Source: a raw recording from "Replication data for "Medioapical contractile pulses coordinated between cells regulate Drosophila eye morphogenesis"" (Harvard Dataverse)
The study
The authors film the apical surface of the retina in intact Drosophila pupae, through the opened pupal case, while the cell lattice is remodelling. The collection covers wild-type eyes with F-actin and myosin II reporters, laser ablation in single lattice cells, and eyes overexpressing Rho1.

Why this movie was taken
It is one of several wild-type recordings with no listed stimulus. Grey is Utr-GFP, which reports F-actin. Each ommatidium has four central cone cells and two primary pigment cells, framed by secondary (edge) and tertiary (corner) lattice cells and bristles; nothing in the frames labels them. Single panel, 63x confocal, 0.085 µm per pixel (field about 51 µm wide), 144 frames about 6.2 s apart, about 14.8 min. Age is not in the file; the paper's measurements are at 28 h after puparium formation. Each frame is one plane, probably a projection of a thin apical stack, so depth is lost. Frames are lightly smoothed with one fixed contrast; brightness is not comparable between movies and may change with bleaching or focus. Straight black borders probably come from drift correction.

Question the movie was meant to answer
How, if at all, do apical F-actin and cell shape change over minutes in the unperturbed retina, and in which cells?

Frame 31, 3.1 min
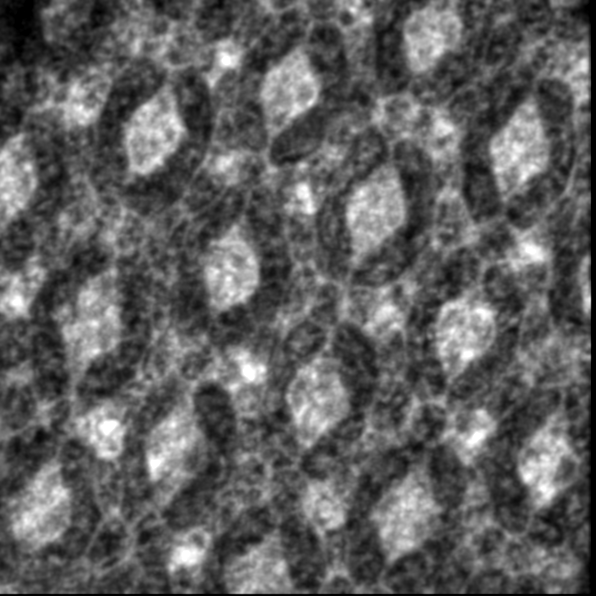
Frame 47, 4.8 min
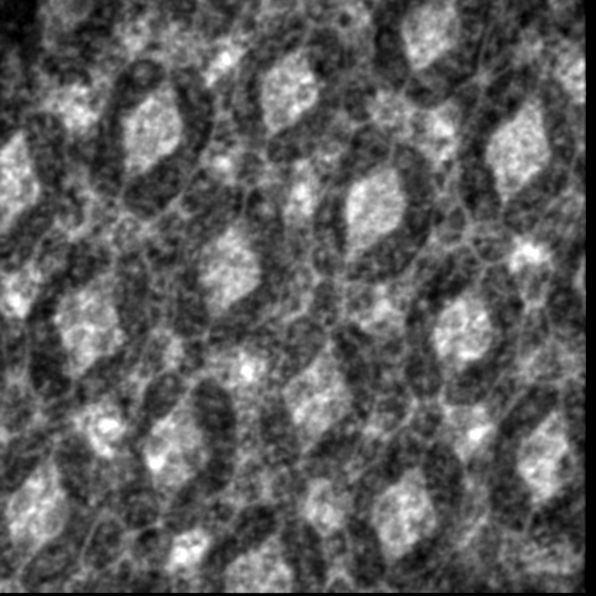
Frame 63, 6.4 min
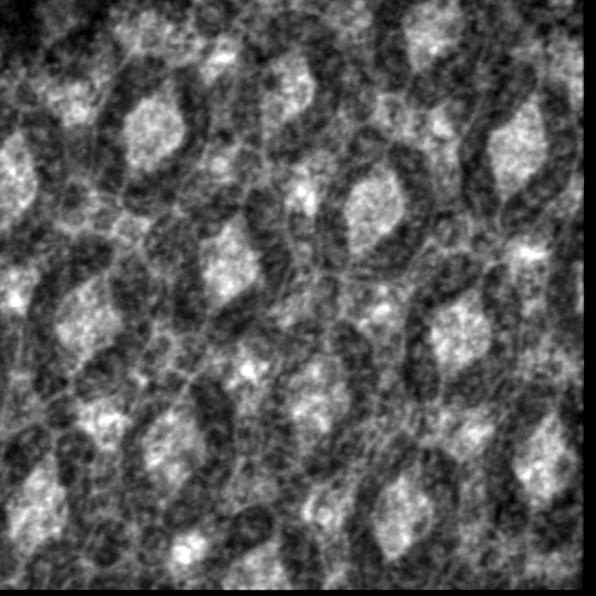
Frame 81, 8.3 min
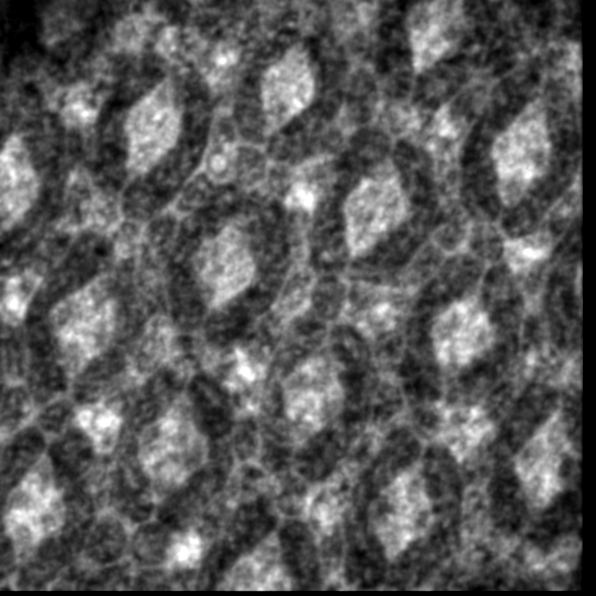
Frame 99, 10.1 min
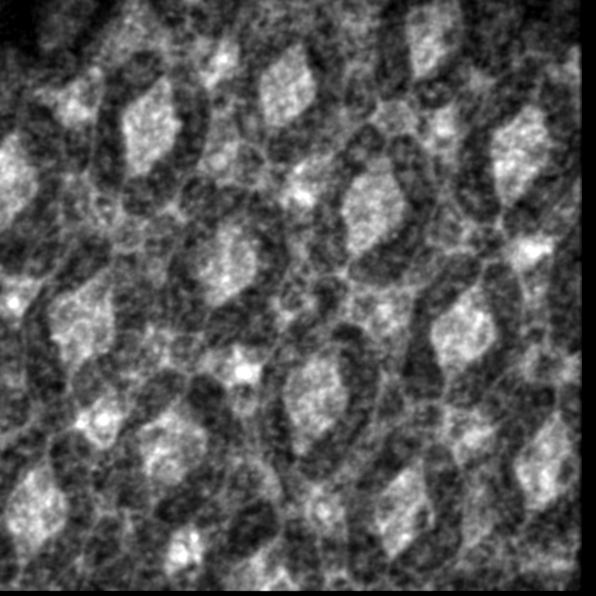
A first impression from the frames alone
One cone-cell-sized compartment loses and regains its apical F-actin while the rest of the core stays bright. Frames: the core looks truncated at 5.5-6.3 min because one bounded compartment goes dark; it refills by about 7.6 min, and the collar and neighbouring cores show no matching change. Knowledge: the background's question concerns apical dynamics, and pulsing is described in the notes for lattice and primary pigment cells. Inference: a single cone cell may switch its medial network off and on independently of its three sisters. Alternatively, its apex may have dipped below the projected stack for about two minutes, which would itself be a cone-cell-specific movement.

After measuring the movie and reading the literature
Part of one cone-cell core briefly goes dark
In 1 of 34 lens-cell clusters filmed in three normal fly eyes, a patch about half the size of one cell's surface lost nearly all its visible actin signal for about two and a half minutes and then regained it; whether the actin was lost or only moved out of the imaged layer could not be tested.

First, what could not be tested. The movie has one plane per time point, probably a projection of a thin apical stack, and no membrane or junction marker. So whether actin was lost, or the surface moved out of the imaged slab, is undecided. The projection could have produced the hole; the frame averaging used here did not, because it is visible in single frames.

What is seen. In 1 of 34 wild-type cone-cell cores in three movies, an upper-left compartment goes dark and returns. Its centre drops from 163 to 48 grey levels in about 0.9 min, stays low, and recovers to 146 over about 1.3 min; the half-width is 2.5 min. The hole peaks at 3.2 um2 in a 24 um2 core, then acquires a rim on the collar side and shrinks. The adjacent bristle and the whole field do not dip, so tissue-wide focus, drift and bleaching are excluded. The next deepest wild-type dip scores 0.47 against 0.91.

What counts against a single cone cell switching off. The dark area is about half of an average cone cell. The top compartment loses a quarter of its signal, starting earlier; right and bottom dip slightly; all three correlate with the dark compartment at 0.64-0.82 over frames 40-80. The upper-left collar dims, and the thresholded core area falls from about 24 to 17 um2, more than the hole explains. The collar outline also weakens by eye. These fit a local dip or dome of the ommatidium about as well as an actin change that is strongest in one cell. A second detector, meant to count shallow holes, failed.

What the other movies add. Under identical scoring, 12 of 13 cores in two Rho1-overexpressing eyes pass the threshold that 1 of 34 wild-type cores passes. I followed rimmed, cone-cell-sized dark domains by eye in only 3 of those cores, all in eye 3; there they open, round up and refill, sometimes in two neighbouring compartments together. Eye 1 scores may reflect motion or shape change. This is an association in two movies, not evidence that Rho1 causes the wild-type event.

Inference. Transient medial actin loss (about 0.4) and a local depth change (about 0.4) are nearly tied; a bleb is less likely (about 0.15). The nearest paper opened, PMC12848579, says that lattice and primary pigment cells pulse medial-apical actomyosin; what would be new is a comparable cycle inside the cone-cell core. The source paper could not be opened, so it may already show this. Full z-stacks with a membrane marker would decide.

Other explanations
1. Local movement in depth: the apex dips or domes out of the imaged slab with actin unchanged (about 0.4). For: the top compartment, other compartments, core area and neighbouring collar change at the same time, and a dome or pit sliced by a thin slab gives a hole with a closing rim. Against: the step from 43-48 to bright within about 1.5 um is steep and the bristle is unaffected. Needs z-stacks; not excluded.
2. Apical bleb or ballooning with a re-forming cortex (about 0.15). For: fast opening, slower closure, late rim; ballooned domains in Rho1 eye 3. Against: the wild-type hole stays within the earlier core outline. Needs a membrane marker; not run.
3. Tissue-wide tilt, focus, drift or bleaching (below 0.05): excluded by flat bristle and field signals and by recovery.
4. Overlying object or vacuole (below 0.05): not directly tested.

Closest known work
Nearest opened: PMC12848579 (passages). It states that medial-apical actomyosin pulses in lattice cells and in primary pigment cells, the latter needed for cone-cell shape. Same: minute-scale apical actomyosin cycles in this epithelium are an established kind. Left as new, if real: such a cycle, or a local apical movement, inside the cone-cell core.
PMC5443664 (passages opened): cone-cell shape, myosin II and N-cadherin; live frames every 10 min with junction markers, so a 2.5 min medial event would be missed.
PMC10737437 (source; not opened): medioapical pulses in lattice cells, from title and record.
PMC4632591 (abstract only): model of bleb retraction by re-formed cortex; not this tissue.

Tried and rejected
Whole-field focus, drift, bleaching: rejected. Patch-dip scan of 34 wild-type cores: one deep event. Centre-surround blob detector: failed; it did not pick out this event, locked onto a long-lived ring in the right compartment, and its bright control scored higher than dark. First Rho1 scoring used a different mask and was replaced by identical scoring of all five movies. A pigment-cell pulse advancing over the core: collar ROIs do not brighten, though the collar outline weakens by eye. Could not be run: z-position, membrane outline, cone-cell segmentation, myosin in the same cell. Not done: per-core event verification in Rho1 eye 1. Literature searches found no report; the last two failed at the limit.

